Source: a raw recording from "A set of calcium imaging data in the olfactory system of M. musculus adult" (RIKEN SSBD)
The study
In vivo two-photon GCaMP imaging of the adult mouse olfactory system (sensory neurons, their axon terminals, mitral/tufted cells), comparing activity during nasal airflow and during odors at several dilutions.

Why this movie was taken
It is one trial of a concentration series that also includes octylamine, other 'Pna' dilutions and a blank. The mouse is living and tracheotomized, with artificial sniffing (one cycle per 0.6 s, inferred). GCaMP3 reports calcium in mitral/tufted cells (dendrites in glomeruli, inferred). The odor is 'Pna' (probably phenethylamine) 1:900, read from the file label. Stimulus times are not recorded; onset at about 55 s is inferred from other sampled trials of the series. Both panels show the same 509 x 24 µm strip (0.66 µm per pixel, enlarged 3x). Top: fluorescence, gray, lightly smoothed. Bottom: dF/F against the 48-53 s mean (4 µm blur, offset not subtracted): black no change, red +30%, yellow +80%, white +150% or more, blue -25%, cyan -50%. The 207 frames are 0.106 s apart, each the mean of 3 scans, covering 48.0-69.8 s of a 73 s recording. No motion or bleaching correction.

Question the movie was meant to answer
Does fluorescence change along the strip around the inferred odor time, and if so where, when and in which direction?

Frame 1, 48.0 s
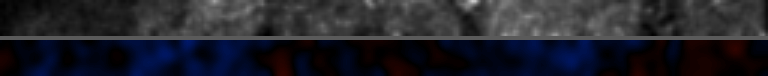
The strip probably crosses several glomeruli of the olfactory bulb, where mitral and tufted cells spread their apical dendritic tufts to receive sensory axons. GCaMP3 fills these dendrites in speckled territories roughly 50 to 125 µm wide, a plausible size for glomeruli, and the darker gaps between them may be periglomerular tissue or vessels. In other work, each glomerulus collects axons from neurons expressing one receptor type. Their glutamate depolarizes the tufts and raises calcium, while local interneurons restrain or silence the output, so an odor can raise calcium in one glomerulus and lower it in its neighbor. Airflow alone can also drive sensory neurons, and here artificial sniffing delivers it about every 0.6 s.

The trial tests which territories respond to dilute Pna. If it is phenethylamine, amine-sensitive TAAR glomeruli, known from the dorsal bulb, are candidates.

At 48.0 s, about 7 s before the inferred odor onset, the mitral/tufted dendrites are near their resting calcium. Two broad territories sit slightly below the baseline mean and smaller patches slightly above it, with no strongly active glomerulus. These weak deviations could be sniff-phase or spontaneous activity, but one frame cannot separate that from detector noise or small tissue movement.

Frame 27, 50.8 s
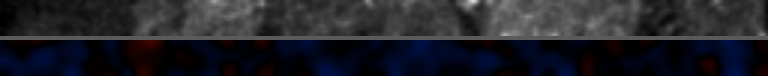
The mitral/tufted dendrites remain in their pre-odor state, but their signal already rises and falls once per artificial sniff. The presumed glomeruli peak together at about 48.2, 48.7, 49.4, 50.0 and 50.5 s, a cycle of 0.6 s. The two brightest, about 85 and 105 µm wide, swing only 5-9% either side of baseline and return to it each time. The 48.0 s dip was one low of this rhythm. In other work, odor-free airflow locks sensory axons and mitral/tufted cells to the sniff, partly through mechanosensation [PMC7378796], so inhaled air is probably driving these glomeruli.

The territory at the end of the strip, beyond the dark gap flanking the widest glomerulus, behaves differently: it swings by only a few percent and is high at 49.8 and 50.4 s, near the others' lows. Separate glomeruli can differ in timing, whereas one uniform focus shift would not produce this. The tissue shows no sideways sliding of even 0.2 µm, although small depth movement with the forced airflow could still add to the swings. Their 0.3 s falls are not too quick for GCaMP3, which decays in about 0.2 s in beating heart cells [PMC4630588]. An odor response must outlast or exceed this rhythm.

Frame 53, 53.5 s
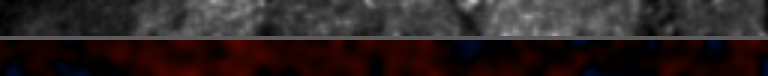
The mitral/tufted dendrites are still in their pre-odor state, pulsing with every sniff and showing no lasting odor-like rise. The 85 µm glomerulus is high at about 51.2, 51.8, 52.3, 53.0 and 53.5 s and low between, by 4-8% each way, so the 0.6 s rhythm continues unbroken. The middle territories peak slightly earlier than it in each cycle, by less than one 0.1 s sample. Such a steady lead could reflect faster airflow-driven input or a different mix of tufted and mitral dendrites, which lock differently to the sniff in other work [PMC7378796].

The end territory again runs out of step, high at 51.6, 52.1 and 53.3 s as the other glomeruli fall or sit low. Opposed timing could come from inhibition timed by the sniff or from tissue tilting with the airflow; these frames cannot exclude tilt. The dim flank follows the main rhythm faintly, so some shared movement or out-of-focus light is possible. The widest glomerulus drifts a few percent lower while keeping its pulses, a reminder that the resting level is not perfectly stable. The weak gain at 53.5 s is one more sniff peak, not an odor response.

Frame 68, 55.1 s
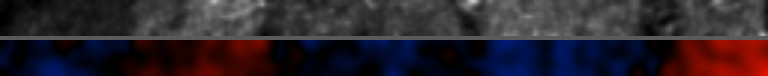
The mitral/tufted dendrites of one presumed glomerulus have probably begun to respond to the odor. The territory at the end of the strip, beyond the dark gap flanking the widest glomerulus, stays within about 3% of baseline from 53.6 through 55.0 s. It then rises by roughly 15-20% in 0.1 s, close to the inferred onset. That is several times its earlier swing, fills the visible 60 µm or so of the territory and stops at the gap. Its speckles brighten without displacement, which argues against sideways sliding, though one sample cannot exclude a focus shift. Sensory axons carrying Pna-driven input probably depolarize these tufts.

The 85 µm glomerulus probably starts at the same moment. It is only about 6% above baseline, more in its inner part, but this is the phase at which each earlier sniff left it 4-9% below. The widest glomerulus and the middle territories are at their usual sniff low, so their small deficit is not a sign of lateral inhibition. Persistence over the next sniffs is the test.

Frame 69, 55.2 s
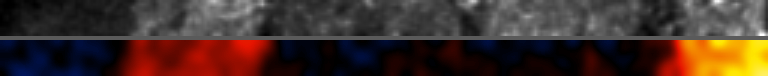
The mitral/tufted dendrites of the end glomerulus are now clearly being driven. Their GCaMP3 signal climbs from under 20% to 60-80% above baseline in about 0.1 s, well beyond any pre-odor swing. The whole visible territory brightens with its speckle pattern still in place, which makes a focus shift a much weaker explanation. So steep a rise suggests a synchronized burst, probably triggered as one inhalation carries Pna to the sensory neurons feeding this glomerulus. Calcium is still rising, so the peak is not yet known.

The 85 µm glomerulus also rises across its full width to about 20%, twice its largest pre-odor peak, so it is responding too. It could receive less sensitive axons for the same odor, with airflow-driven input adding to its signal. The widest glomerulus and the middle territories are near baseline, as expected while they leave their sniff low, so nothing here points to lateral inhibition. The odor's input is apparently reaching selected glomeruli, although its timing remains inferred.

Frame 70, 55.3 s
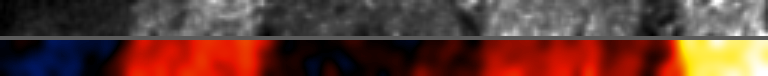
The mitral/tufted dendrites of a third presumed glomerulus have joined the response. The widest glomerulus goes from near baseline to roughly 20-30% above it within 0.1 s, two to three times its largest pre-odor swing, while its speckles brighten in place. Its strip beside the dark gap gains less, about 15%. The dim flank stays slightly low and the middle territories gain only a few percent, so movement of the whole field is an unlikely cause.

The end glomerulus still leads, climbing from 60-80% to about 100-130%, and the 85 µm glomerulus reaches about 30%. The first two left their resting range within about one 0.1 s sample of each other, and the widest follows one or two samples later, all within one inhalation. In other work, glomeruli with high-affinity receptors activate earlier after inhalation and respond more strongly [PMC12236928], which would fit this order. Delayed relay through the bulb network could also contribute. The dark gap brightens too, perhaps from out-of-focus dendrites or scattered light. Nothing indicates suppression of the widest glomerulus.

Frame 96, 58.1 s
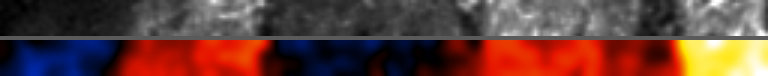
The mitral/tufted dendrites of all three glomeruli sustain a response that is rebuilt by each inhalation, then start to lose calcium. The end glomerulus passes 140% above baseline by 55.4 s, exceeds the 150% limit of the scale at the 55.9 and 56.6 s sniff peaks, and dips between them to about 135-140%. The 85 µm glomerulus peaks at about 54% in the same two sniffs. The widest climbs sniff by sniff, from 39% at 55.5 s to 68% at 55.9 s and 71% at 56.6 s, so it builds nearly as fast as the others and falls 20-25 points between pulses. Repeated inhalations therefore renew the drive before calcium and GCaMP3 fully recover. Its strip beside the dark gap responds less and may contain different dendrites.

At 58.1 s the end glomerulus is near 110% and the others near 30%, but this is a sniff trough; the peaks have fallen more gently, as receptor adaptation or growing inhibition would predict. The middle territories stay near baseline.

The dim flank sinks 5-9% within half a second of the response and stays there, losing most of its sniff pulse. This probably shows inhibition: it also dips in this series' Pna 1:100 trial, and octylamine roughly doubles its signal, so it holds responsive dendrites.

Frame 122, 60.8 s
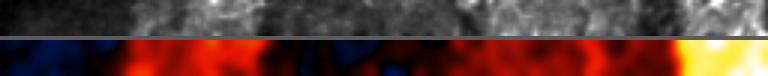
The mitral/tufted dendrites are still driven by Pna about 6 s after the inferred onset, but each inhalation yields less. The end glomerulus peaks at about 140% above baseline at 58.4 s, 129% at 59.5 s and 116% at 60.8 s, while the lows between sniffs sink from about 113% to 78%. The 85 µm glomerulus declines in parallel, from peaks near 38% to 26%. Receptor adaptation, inhibition or falling odor could explain this slow decay.

The pulses are probably calcium rather than focus movement. The end glomerulus, out of step before the odor, now pulses almost in step with the 85 µm glomerulus, and far more strongly. The dim flank, still 5-9% below rest for most of the interval, has nearly stopped pulsing. A repeated shift in depth should not change its timing or strength by tissue.

The widest glomerulus behaves differently. Its sniff peaks hold at 36-41% through 60.2 s, lagging the 85 µm glomerulus by nearly 0.1 s, and then the 60.7 s inhalation raises it to only 18%. So abrupt a failure, while the other two still respond, suggests inhibition or input falling below threshold in these dendrites. The narrow band near its dark-gap side stays higher, near 28%, perhaps other dendrites.

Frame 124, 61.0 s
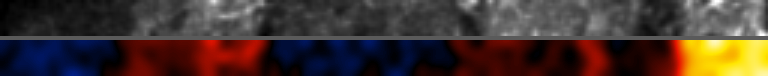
The mitral/tufted dendrites pass through the falling phase of one more sniff, not the end of the odor response. From 60.8 to 61.0 s the end glomerulus falls from about 116% to 85% above baseline, the 85 µm glomerulus from 25% to 13%, and the widest from 17% to 6%. The fall comes one 0.6 s cycle after the 60.5 s low, so it most likely marks calcium clearing between two inhalations. A drop this quick is within the reach of GCaMP3.

The middle territories slip only from about 1% above baseline to 3% below, their usual low, so this is no evidence for lateral inhibition. In the uncorrected signal they and the dim flank lose 3-5% of their fluorescence, against 9-15% in the responding glomeruli. Detector background mutes the change in dim tissue, however, so a small shared movement with the airflow may still contribute.

The pattern of odor drive survives: the end glomerulus still dominates, and the inner part of the 85 µm glomerulus and the narrow band near the dark gap stay higher than their neighbors, perhaps reflecting differently driven dendrites. The widest glomerulus is now at its lowest since the response began.

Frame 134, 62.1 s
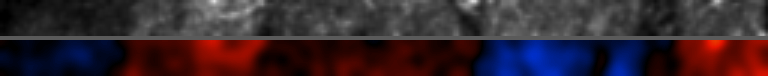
The odor-evoked drive to the end glomerulus is probably ending, while the mitral/tufted dendrites of the widest glomerulus drop below rest. The next sniff lifts the end glomerulus only from about 70% to 80% at 61.3 s, where earlier sniffs added about 30-40 points. It then falls to 38% by 61.8 s and 17% by 62.1 s, halving in roughly 0.4 s, as expected when input stops and calcium is extruded. Odor removal about 6 s after the inferred onset is a likely cause, and growing inhibition could speed it.

Other dendrites are released at the same moment. The dim flank leaves its odor-period deficit and climbs from 5% below baseline to 5-7% above it at 61.3-61.4 s, then settles again, while the middle territories shift up to swing between 0 and 11%. A brief rebound as lateral inhibition lifts would explain both.

The widest glomerulus barely pulses at 61.3 s, reaching about 6%, and sinks to about 13% below baseline by 62.1 s. Its speckles stay in place and its narrow band near the dark gap stays close to baseline. Inhibition or post-excitation hyperpolarization may be silencing airflow-driven activity, although tilt or slow drift remains possible. The 85 µm glomerulus fades while still pulsing, from 26% at 61.2 s to 7% at 61.7 s and 18% at 62.0 s.

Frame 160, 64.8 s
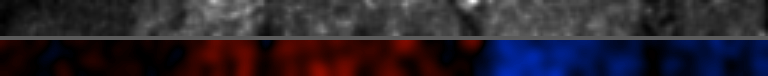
The mitral/tufted dendrites of the end glomerulus have lost their odor-evoked calcium, which supports the earlier reading that Pna-driven input was ending. Their signal falls from about 17% above baseline at 62.1 s to roughly 3% at 62.5 s and 5% below by 63.0 s, then stays slightly low with almost no sniff pulse. The drop flattens as it nears rest, as expected when calcium is extruded and GCaMP3 unbinds.

The widest glomerulus reaches its lowest level, about 17% below baseline, at 62.3-62.4 s and then stays 10-15% below. Its sniff pulses are now only 2-3% either side of that level, less than half their pre-odor size. Weaker pulses are what silencing by inhibition or hyperpolarization would produce, whereas drift would lower the level without muting the rhythm so much. Tilt is still not excluded.

The 85 µm glomerulus is close to rest: it pulses every 0.6 s between about 5% below baseline and 10-12% above, so its odor response is nearly gone. Its outer part sinks lower than its inner part. The middle territories pulse between 0 and 11%, still slightly raised since the odor ended. The low at 63.5 s is simply one of these sniff troughs.

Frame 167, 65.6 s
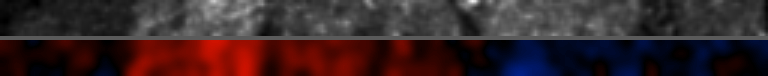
The mitral/tufted dendrites of the 85 µm glomerulus still receive an input with every sniff after the main odor response, and the latest pulse is larger. Their signal peaks at about 12% above baseline at 64.9 s, sinks to baseline by 65.2 s, then climbs to about 18% at 65.6 s, up to 20% in the inner part. The highs are one 0.6 s cycle apart, continuing the pre-odor rhythm, so airflow acting on sensory neurons is enough to explain the timing. The larger peak could mean residual Pna, recovering excitability or less inhibition.

The middle territories pulse in nearly the same rhythm, reaching about 10% slightly before the 85 µm glomerulus. Some movement with the forced airflow may contribute, but it would not by itself enlarge one glomerulus's pulse.

The widest glomerulus recovers to about 5% below baseline at this peak, its highest level since it dropped, though its part beside the middle territories stays lower. The end glomerulus returns close to rest. Inhibition may be lifting, but a shared rise this brief could be sniff phase.

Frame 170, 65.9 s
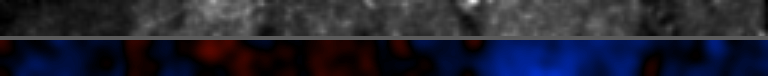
The mitral/tufted dendrites enter the falling phase of another sniff. The 85 µm glomerulus steps down from about 18% above baseline to 2% within 0.3 s. The middle territories lose about 8 points, the widest glomerulus about 7 and the dim flank about 6, while the end glomerulus loses only a few.

The low comes about 0.6 s after the one near 65.2-65.3 s, one sniff cycle. Calcium clearing between airflow-driven pulses would explain the larger fall in the 85 µm glomerulus, and GCaMP3 can decay this quickly in other cells [PMC4630588]. The weakly labeled flank joins in, so a small focus movement with the airflow may add to it. A trough back at baseline leaves little sign of sustained drive to the 85 µm glomerulus.

The widest glomerulus is again about 12% below baseline and stays 13-14 points under the middle territories at both phases. Its 65.6 s recovery was therefore mostly sniff phase; lasting suppression, drift or tissue tilt could maintain the offset.

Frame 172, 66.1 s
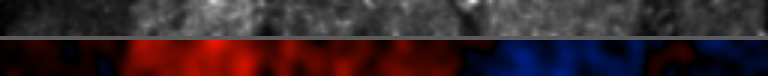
The mitral/tufted dendrites of the 85 µm glomerulus receive the next sniff-linked pulse. Their GCaMP3 signal climbs to about 6% by 66.0 s, then jumps across the territory's full width to 16-20% above baseline by 66.1 s, with speckles in place. This high comes one sniff after the one at 65.6 s and is just as large, so the stronger pulsing is not a single event. Airflow renewing sensory input with each inhalation would fit, with residual Pna as a possible addition.

The middle territories rise first, to about 7% by 66.0 s, then gain little more as the 85 µm glomerulus surges. The same slight lead was present before the odor, so it belongs to the resting airflow rhythm of this tissue. One uniform focus shift would not produce it. The dim flank rises by about 6 points from its low, so a small shared movement may contribute.

The widest glomerulus gains about 5 points and stays about 7% below baseline, leaving suppression or tilt unresolved. The end glomerulus stays near rest, with no sign of renewed odor drive.

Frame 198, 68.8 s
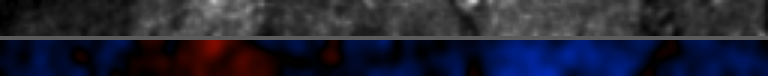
The mitral/tufted dendrites keep pulsing with every sniff about a near-resting level, with no renewed odor response. The 85 µm glomerulus peaks at about 18-23% above baseline at 66.2, 66.7, 67.4, 67.9 and 68.5 s and returns to 2-5% between, so every inhalation produces a pulse of similar size. Its peaks are now roughly twice those just after the odor ended, while the middle territories' peaks slowly shrink from 9% to 6%. This opposite trend suggests that excitability or airflow-driven input is recovering in this glomerulus, or that residual Pna adds to it; shared movement would change both alike.

The widest glomerulus pulses too and partly recovers. It reaches baseline at 67.4 s and about 1% below at 68.0 s, but its lows are still 7-12% below, and it is at 11% below at 68.8 s. Its deficit relative to the middle narrows from about 16 points at 66.1 s to 6-10 points, perhaps because inhibition is weakening or tilt is relaxing. The end glomerulus stays a few percent below rest and barely pulses.

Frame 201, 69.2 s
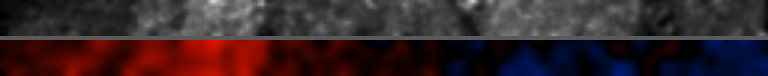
The mitral/tufted dendrites of the 85 µm glomerulus enter another sniff-linked rise, with no return of the odor response. Their signal changes little by 69.0 s, when the outer part even dips slightly. It then climbs across the territory to about 14% above baseline at 69.1 s and 18% by 69.2 s. This high follows the one at 68.5 s by one 0.6 s cycle, as inhalation-driven input would predict. The middle territories again rise first, by about 8 points, and are already falling when the glomerulus peaks.

The dim flank, however, climbs about 13 points, as much as the glomerulus, to 9% above baseline, well beyond its usual peaks of 2-4%. Movement with the airflow or out-of-focus light from the neighboring glomerulus could contribute. Since the flank also contains dendrites that lost signal during the odor, a stronger pulse of their own is possible too.

The widest glomerulus recovers from 11% to about 3% below baseline, within its usual swing, so lasting disinhibition is not shown. The end glomerulus barely changes and stays slightly below rest.

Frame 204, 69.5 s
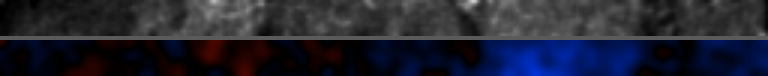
The mitral/tufted dendrites enter the falling phase of the same sniff-linked swing. The 85 µm glomerulus slips to about 14% above baseline at 69.3 s, then to 7% and finally 2% by 69.5 s, with its inner part clearing last. The low comes about 0.5 s after the one at 69.0 s, roughly one 0.6 s cycle, and calcium extrusion between inhalations can explain it.

The middle territories fall sooner, reaching baseline by 69.3 s and about 3% below it by 69.4 s. They also led the rise, as in the pre-odor rhythm, so the 85 µm glomerulus is slightly delayed in both directions. Later sensory input or slower-clearing dendrites would produce that delay. The dim flank loses about 9 points back to baseline, so a shared focus shift may supply part of the fall.

The widest glomerulus sinks back to about 13% below baseline, so its recovery was sniff phase; lasting inhibition and drift remain unresolved. The end glomerulus stays about 5% below rest and hardly swings, with no renewed odor drive.

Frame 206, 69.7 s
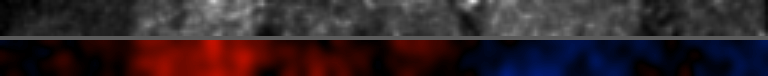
The mitral/tufted dendrites of the 85 µm glomerulus receive another sniff-linked input, with no return of the odor response. Their GCaMP3 signal rises from about 2% above baseline to 7% at 69.6 s, then to 15-18% across the full width by 69.7 s, about one sniff after the last high. The middle territories again lead, reaching 4% by 69.6 s and 6% by 69.7 s.

This time the dim flank stays within about 2% of baseline and does not join the final surge, which stops sharply at the glomerulus edge. The surge is therefore not just light or movement shared with the flank, and airflow-driven input, with or without residual odor, is the more likely source. The flank's large rise one sniff earlier was evidently separate.

The widest glomerulus recovers to about 5% below baseline, within its usual swing, so suppression and drift stay unresolved. The end glomerulus, the strongest responder to Pna, stays slightly below rest about 8 s after its signal collapsed.

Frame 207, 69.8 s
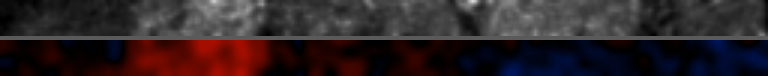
The mitral/tufted dendrites of the 85 µm glomerulus hold their latest sniff-linked calcium rise while their neighbors begin to fall. Their GCaMP3 signal stays near 15% above baseline up to the inner edge, whereas the adjoining middle territories slip from about 6% to 3%. The middle has again led by about a frame or less, as it did before the odor, so the lag is a standing feature of the airflow rhythm here rather than an aftereffect of Pna. Airflow-driven sensory input would suffice, although residual Pna or a small shared movement could add to it.

The widest glomerulus rises to about 3% below baseline at this sniff peak; suppression and slow drift cannot be separated here. The end glomerulus stays slightly below rest.

The recording therefore closes with the main Pna response over. It was selective and strongest in the end glomerulus, with weaker drive to two others. The dim flank lost signal during the odor and recovered as it ended, while a later dip in the widest glomerulus has largely faded but remains unexplained.

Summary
Sensory axons probably excite mitral/tufted dendrites in each glomerulus, GCaMP3 reports the resulting calcium, and local interneurons can restrain it. From 48.0 to 55.0 s the dendrites pulsed with every 0.6 s sniff by 4-9%, probably airflow-driven input with some movement. At 55.1 s the end glomerulus rose, reaching 60-80% above baseline at 55.2 s and exceeding the 150% display limit by 55.9 s. The 85 µm glomerulus started almost together with it and peaked near 54%; the widest followed at 55.3 s and reached about 70% by 55.9-56.6 s. Each inhalation renewed the response, with slowly falling peaks. The middle territories were barely recruited, and the dim flank sank 5-9% until about 61.2 s. The widest lost its large pulses at 60.7 s, and the end glomerulus returned to rest between 61.3 and 62.5 s, probably because odor left. The flank and middle rose as it did. The widest stayed 10-17% below baseline from 62 to 65 s, then partly recovered. The 85 µm glomerulus kept pulsing with the sniff to 69.8 s.

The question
Mostly answered for this trial. Fluorescence changes near the inferred odor time: three glomeruli rise from 55.1-55.3 s, most strongly at the end of the strip, and stay raised for about 6 s, while the middle stays near baseline and the flank falls. The strip does not slide sideways by even 0.2 µm, and the response borders are sharp. In this series' blank trial no territory rises by more than about 25%, and the Pna 1:100 trial drives the end and 85 µm glomeruli again, so odor is the likely cause. Stimulus times are unrecorded, depth movement was not measured, and uncorrected detector background makes the percentages too small, especially in dim tissue. The late deficit in the widest glomerulus cannot be called suppression with certainty, because the blank also drifts there, averaging about 9% below baseline late in the trial.

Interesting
1. The odor also lowers calcium. The dim flank dips at Pna onset and is released at its end; it dips in the 1:100 trial too, although octylamine strongly excites it. The widest glomerulus is excited for seconds here but only briefly at 1:100, where it then falls below rest, and here its later deficit comes with sniff pulses less than half their former size. Inhibition between glomeruli could explain both, and non-monotonic mitral/tufted glomeruli are reported elsewhere [PMC11908152]. Confidence is moderate for the flank and low to moderate for the widest. Repeats, a calcium-insensitive reference dye and GABA receptor blockade would test this.

2. The 0.6 s rhythm is present before, during and after odor, and in the blank. Its timing differs by territory: the middle leads the 85 µm glomerulus by about 0.07 s, and the end glomerulus is about a third of a cycle out of step until odor brings it nearly into step. Confidence is high for the rhythm and moderate for its largely neural origin. Recording sniff phase, stopping airflow and changing its rate would separate neural input from movement.

3. The three responses differ more in size and ending than in start or peak: they begin within about 0.2 s and reach near-maximum by the second or third sniff, but the widest fails about half a second before the end glomerulus declines. Receptor sensitivity or inhibition could set this order. Confidence is high for size and moderate for order. Comparing the Pna dilutions, with axon-terminal imaging in the same glomeruli, would test whether it arises in sensory input.

